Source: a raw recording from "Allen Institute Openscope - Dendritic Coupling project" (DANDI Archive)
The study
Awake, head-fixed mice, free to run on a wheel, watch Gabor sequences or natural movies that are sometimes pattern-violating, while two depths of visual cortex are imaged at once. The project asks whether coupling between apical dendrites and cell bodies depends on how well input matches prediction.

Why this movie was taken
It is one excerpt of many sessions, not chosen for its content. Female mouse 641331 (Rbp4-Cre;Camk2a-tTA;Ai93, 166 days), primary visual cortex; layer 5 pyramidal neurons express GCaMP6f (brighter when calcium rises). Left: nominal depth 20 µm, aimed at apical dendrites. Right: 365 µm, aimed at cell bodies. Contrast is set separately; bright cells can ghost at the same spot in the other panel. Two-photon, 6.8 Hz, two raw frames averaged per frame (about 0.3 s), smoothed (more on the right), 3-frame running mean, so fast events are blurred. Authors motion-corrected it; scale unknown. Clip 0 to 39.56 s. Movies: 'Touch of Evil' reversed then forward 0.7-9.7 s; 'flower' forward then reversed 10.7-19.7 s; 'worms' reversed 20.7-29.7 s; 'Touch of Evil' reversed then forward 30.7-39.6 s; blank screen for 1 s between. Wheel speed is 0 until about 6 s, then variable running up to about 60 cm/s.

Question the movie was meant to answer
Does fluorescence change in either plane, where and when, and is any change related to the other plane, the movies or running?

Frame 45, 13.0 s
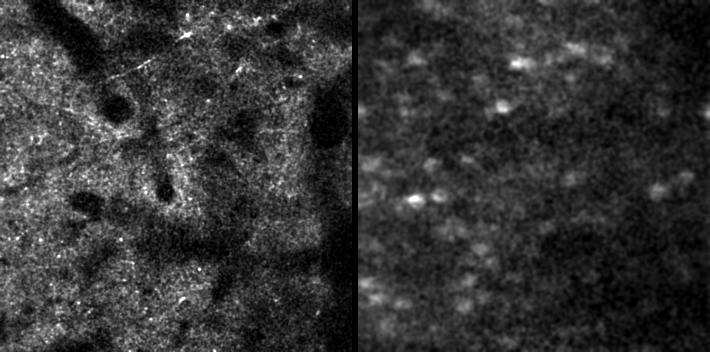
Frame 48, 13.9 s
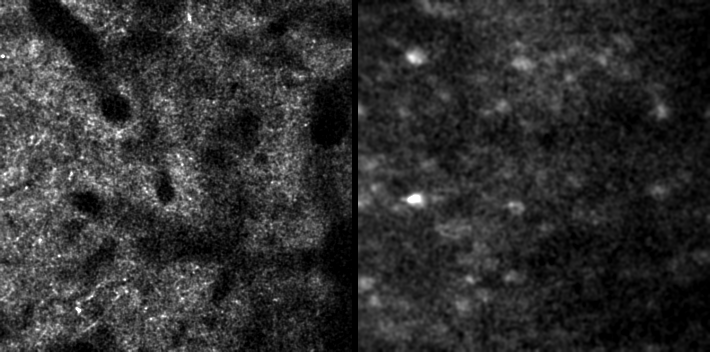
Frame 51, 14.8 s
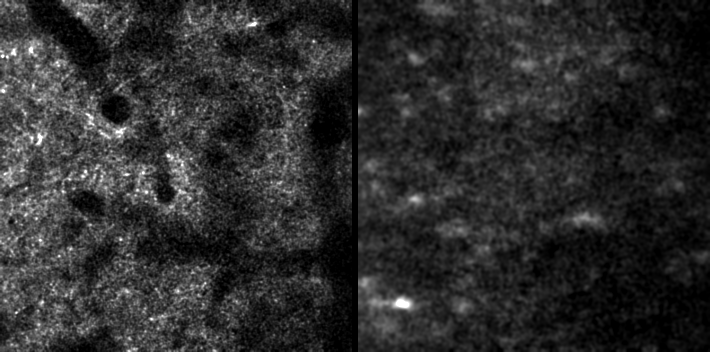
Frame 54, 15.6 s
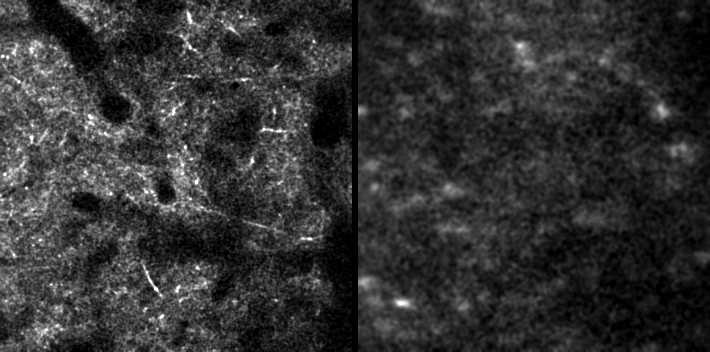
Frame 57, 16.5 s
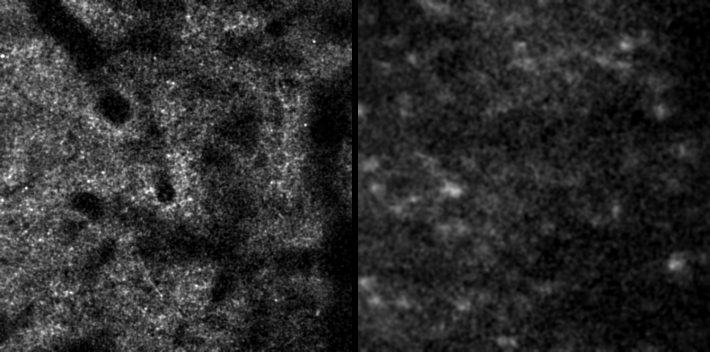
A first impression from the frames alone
A layer 5 group active at 13.0-13.9 s appears to reassemble, more dimly, at 19.5-20.4 s across film offset. Seen: the notes paired only two somata across these episodes. The contact sheets at 13.3-13.9 s and 20.1 s suggest about five sources at matching positions: the upper-left soma, one of the lower pair, two far-side somata and a weak patch that was ring-shaped at 13.9 s. Intervening sheets at 16.5-19.2 s show mostly different cells. Established: cortical ensembles recur both with stimuli and spontaneously. Inference: a partly preserved group was re-engaged as 'flower' ended and the screen went blank, either as an after-response or as a spontaneous recurrence. The first episode falls 2.3-3.2 s after film onset, so neither equal time nor mirrored film time links the two. A shared tissue position that brings the same cells into focus is the main alternative.

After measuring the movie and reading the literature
Same few deep cells light up together twice
In a mouse's visual cortex, six of the ten deep spots bright just before a film ended had also been bright together about six to seven seconds earlier, but this happened once in one 40-second clip and its cause is untested.

Layer 5 cells in this clip fire sparsely. A group seen at about 13 s seemed to return, dimmer, at about 20 s. The tests needed to name a cause (full session, axial position, pupil, repeated 'flower' films) cannot be run here, so I commit to the recurrence and not to its origin.

Six of 64 sources are active in both windows, out of 17 in the first and 10 in the second. Crops show the five main spots in the same places. Two named details fail: the weak middle patch does not return, and only three of five measured cells are dimmer.

Is this more than coincidence? Across the whole clip, the largest sharing of event onsets falls on these two episodes in all six settings. Swapping cell identities while keeping every event time, which preserves moments when many cells fire, gives P 0.012-0.024 in five settings and 0.12 in one. Other whole-clip tests give 0.06 and 0.074, and a strict one-frame lag test fails. The evidence is moderate, from one recurrence found by looking. S2, S3 and S4 are chosen in every setting; the rest vary.

The group is loose. Eleven of 17 first-episode cells do not return, the order of firing is not kept (rho 0.26), and three members fire elsewhere without the others. In the same mouse six days earlier, without 'flower' in the clip, matched positions show no joint firing.

Five of six cells reach half-rise before the film ended at 19.7 s. The recurrence straddles the offset but did not start as a response to it. Film content, gaze, running or an internal recurrence remain untested.

Could processing make it? The clip is 1% of the recording, two raw frames are averaged, and a three-frame running mean blurs events. This widens apparent overlap by a few tenths of a second and hides exact order, but the nulls use the same blurred traces and it cannot make particular cells return six seconds later. No projection in depth is involved. A small axial shift could favour the same cells: background with cells masked is slightly more alike than usual (r 0.01-0.13), which shared neuropil could also give. Lateral shift is at most 0.3 px, and the cells rise at different times, so focus is unlikely as the main cause but not excluded.

The nearest paper opened, PMC8376248, reports recurring ensembles in awake visual cortex, in layer 2/3. What remains new is one small layer 5 example during natural films.

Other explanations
1. Chance overlap of sparse cells, found by looking: about 20%. For: one recurrence, P 0.06-0.12 in some whole-clip tests, member list varies with settings. Against: most whole-clip nulls P 0.02 or less, including one that keeps population bursts.

2. Shared tissue (axial) position as main cause: about 10%. For: masked right-panel background is more alike between episodes than usual (r 0.01-0.13, 96-99.7th percentile); left panel r 0.03-0.07, 84-97th. Shared neuropil would do the same. Against: lateral shift at most 0.3 px; half-rises spread over 1.0-1.7 s; 11 of 17 cells do not return. Axial displacement was not measured, so this is not excluded.

3. Similar film content or gaze at two moments: a version of the best reading, untested. Mirroring about the film's midpoint does not match, but the flip time is not in the record, so mirrored time is not excluded in general.

4. Film-offset response as the start: under 5%.

5. Crosstalk: under 3%. Left-panel changes at these spots reach at most about 13 grey levels, right up to 106; S1 and S2 do show small left-panel rises of 10-13.

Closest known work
Nearest: PMC8376248, opened at keyword passages, Long-term stability of cortical ensembles. Same: awake mice free to run, visual cortex two-photon, coactive pyramidal groups recurring in spontaneous and evoked activity, tested by circular shift. Differs: layer 2/3, gratings and static screen, many recurrences over days. Left as new: only a single two-bout example in layer 5 during natural films.
PMC11015011, opened at keyword passages: visual cortex ensembles with specifically inactivated members; gratings.
PMC6974354, opened at keyword passages: V1 layer 5 soma-tuft coupling; passages read concern compartments of single cells, not recurring groups.
PMC10372447, abstract opening only, not opened: layer 5 corticocollicular population activity in auditory cortex.

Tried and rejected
- My first draft said the order was roughly kept; measured, it is not (rho 0.26).
- Masked background similarity first reached the 99.9th percentile, but cell signal leaked through the filter; masking first gives r 0.01-0.13.
- The common-lag test at threshold 4 picks a set without S1 and S6 and with (105,143), so its P values are not for exactly the six cells.
- Same film sequence shown twice ('Touch of Evil' reversed then forward): no shared-lag onsets at lags 97-110 frames; the mouse was still at the first start and running at the second.
- Lag-test control: rec_15985168 gives 8 ROIs at f99/f132, P 0.003, about 10 s apart near two film starts. The other 4 movies apart from these two show no excess (P 0.85-1.0).
- Day-183 registration was poor for several cells (r 0.37-0.72).
- The 58 other ROIs are not clearly alike between episodes (r 0.12, 93rd percentile).

